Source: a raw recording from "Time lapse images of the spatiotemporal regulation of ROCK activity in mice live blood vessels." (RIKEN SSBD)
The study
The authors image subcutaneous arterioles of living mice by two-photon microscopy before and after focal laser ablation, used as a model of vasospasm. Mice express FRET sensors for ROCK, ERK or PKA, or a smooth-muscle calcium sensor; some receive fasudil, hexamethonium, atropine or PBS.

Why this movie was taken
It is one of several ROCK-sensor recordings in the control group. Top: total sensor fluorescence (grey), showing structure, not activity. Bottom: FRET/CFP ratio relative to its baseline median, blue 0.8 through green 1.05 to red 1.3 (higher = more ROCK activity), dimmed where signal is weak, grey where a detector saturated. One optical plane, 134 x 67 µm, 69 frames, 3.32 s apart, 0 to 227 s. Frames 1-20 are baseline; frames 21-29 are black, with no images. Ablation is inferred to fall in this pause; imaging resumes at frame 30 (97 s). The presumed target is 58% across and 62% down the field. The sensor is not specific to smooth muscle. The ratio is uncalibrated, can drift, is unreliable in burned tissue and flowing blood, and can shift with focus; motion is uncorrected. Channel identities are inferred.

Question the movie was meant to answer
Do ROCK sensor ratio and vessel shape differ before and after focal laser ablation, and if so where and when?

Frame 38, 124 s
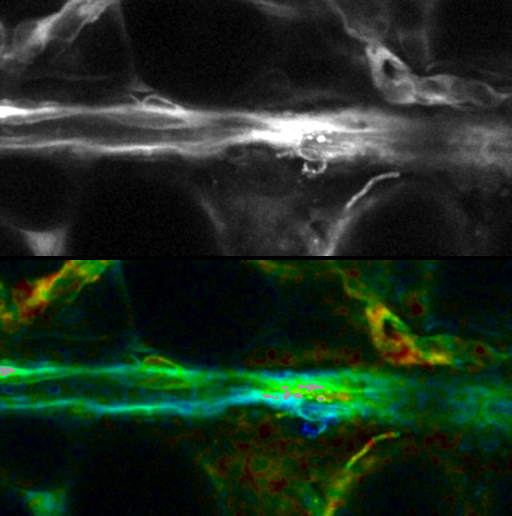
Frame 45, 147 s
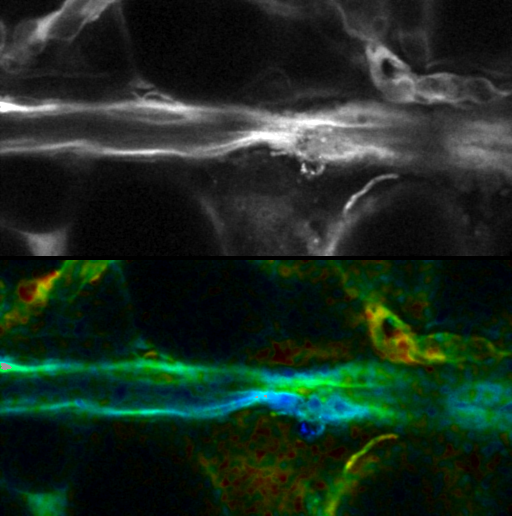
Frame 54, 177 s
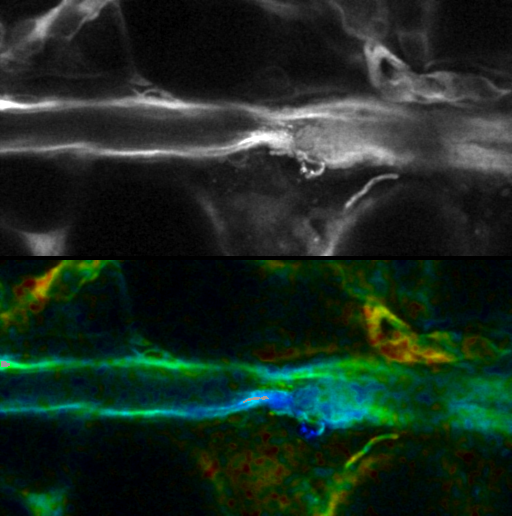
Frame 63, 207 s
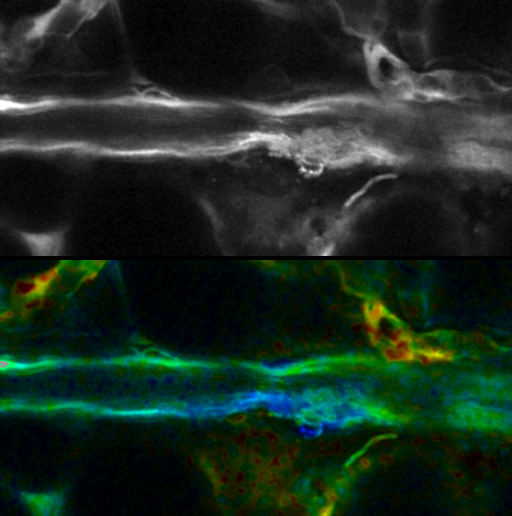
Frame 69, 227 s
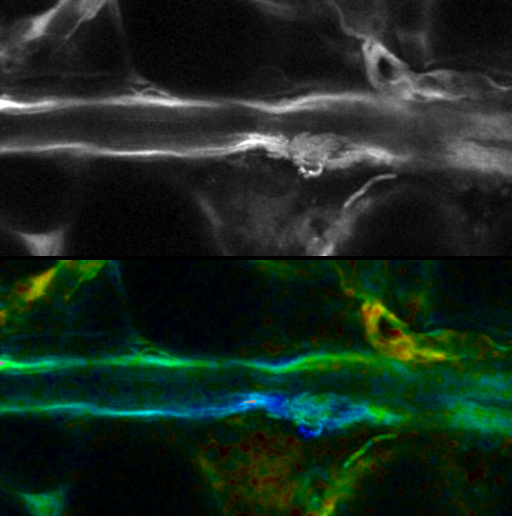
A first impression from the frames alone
The sensor ratio falls progressively along one wall, leading into the neck. The wall is intact-looking and near or above baseline at 97-110 s, then loses ratio over tens of seconds, to 10-16% below baseline across about 30-35 µm, with the strongest loss near the burn. The upper wall farther along does not follow. The delay and one-sidedness argue against direct burning. The extent fits one or two elongated endothelial cells joined to the wound edge. Real ROCK loss, acidification acting on the sensor, or leakage from a dying cell all remain possible.

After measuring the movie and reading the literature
Vessel wall beside laser wound slowly loses signal
After a laser spot-burn on a living mouse arteriole, the wall next to the burn has a normal ROCK-sensor ratio at first and then loses 5-16% over about half a minute, clearly in this movie and near the burn in 2 of 5 others; the cause was not tested, and injury to cells at the wound edge is the likeliest.

The laser burn makes this arteriole clamp down from about 15 to 5-8 µm. When imaging resumes, the wall beside the burn has a normal sensor ratio, about 1.03 at 7-23 µm. It then falls to 0.88. The loss tapers from about 16% near the burn to 5% at 37 µm, while the opposite wall at 15-39 µm stays at 0.98-1.00. Baseline scatter is 0.009-0.016. In an unselected tile count, 18 of 32 tiles near the burn fell by more than 5%, against 6 of 25 far away.

What was not tested comes first for the cause. There is no viability dye, pH sensor, dead sensor, border marker or unablated movie, so neither ROCK loss nor injury is demonstrated.

Could one optical plane and processed data produce it? In part. The vessel reopens during the fall, so the plane passes from wall surface to wall edge; at 18-31 µm the two coincide, and distant wall loses 3-5% at the same time, returning close to its baseline. But at the neck the ratio dropped from 1.01 to 0.93 at constant width, and walls of equal brightness end at 0.89 and 0.99. Background subtraction does not remove the fall. Raw channels were unavailable; ratios are decoded from colours.

The first reading needs trimming. The fall also touches a thin strip of the opposite wall at the burn's level and the lower wall across the burn. A smooth ramp fits better than steps, so 'one or two endothelial cells' is a guess.

Two of five other movies show a delayed fall confined near the burn: a control (9 of 23 near tiles, 0 of 23 far; one flank) and a PBS movie (6 of 29, 0 of 28; one narrow strand while most near tissue rises). A hexamethonium movie falls near and far, so it does not count. Two controls do not show it; one is mostly saturated and the other was already low at first look.

Collateral injury is the simplest account, by inference: the low zone joins burned material, does not recover and weakens with distance. Delayed lysis after laser wounds is known in fly epithelium, and related sensors lose ratio on membrane rupture or acidosis. Against leakage, the 7-15 µm wall here keeps its brightness, which leaves a real local ROCK drop possible. The source paper was not found and may discuss this. Averages taken near a burn may mix injured with responding wall.

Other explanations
1) True local fall in ROCK activity in living wall cells (about 0.2). For: near-constant total brightness at 7-15 µm; nearby perivascular cells rise to 1.14. Against: no recovery, graded from burned tissue; no specificity control. The FRET/CFP split (F 0.95-1.00, C 1.11-1.17) is derived from the ratio and an assumed total, so it is not independent.
2) Change of focus or of wall layer in plane during reopening (about 0.15). For: coincidence at 18-31 µm, the 3-5% fall of distant wall, and the widespread fall in the hexamethonium movie. Against: upper wall reopens without falling; the neck falls before reopening; final edge-on geometry like baseline is 12-16% lower at 7-31 µm.
3) Burn autofluorescence, bleached acceptor or leaked material (about 0.07). Against: near-baseline first frames, survives background subtraction. Not excluded within about 5 µm.
4) Imaging bleaching or slow drift (about 0.03): opposite wall stable and distant wall near its baseline.
5) Relaxation-linked ROCK fall: the opposite wall relaxes with no fall.

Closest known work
Nearest opened: PMC8476025 (passages read), Drosophila pupal epithelium: nested zones of rupture, delayed lysis by 90 s to minutes, nuclear-membrane and plasma-membrane damage around pulsed-laser wounds. Same: cells that outlast the shot fail over tens of seconds. Left as new: mouse arteriole in vivo, a FRET ratio rather than marker loss, a wall-following strip; the identity of the process is only inferred.
PMC9722793 (passages read): ratio of a necroptosis sensor declines abruptly, tentatively from sensor release through ruptured membrane.
PMC8471286 (passages read): YFP-based FRET falls with acidosis, measured with a null sensor.
PMC7895973 (passages read): laser membrane holes close in about 5-7 s in MCF7 cells, faster than this fall.
PMC11548655 (passages read): another ROCK sensor; ROCK rises with calcium in fibroblasts.
PMC7383902 (passages read): review of in vivo FRET imaging; no arteriole ablation in the passages returned.

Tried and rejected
A travelling front: half-times not ordered with distance. Sharp cell-border steps: a ramp fits better. Wall tracing in the PBS movie jumped between walls, so fixed ROIs were used. Radial averages around burns diluted the effect: the PBS movie's mean near ratio rises. My first count of 3 of 5 replicates was cut to 2 of 5 after the unselected tile count showed that the hexamethonium fall is not local. Always-saturated or blank pixels plot dark navy in a check and were not read as low ratio. The late upper-wall trace near the neck can miss the outer strip, so row profiles were used.

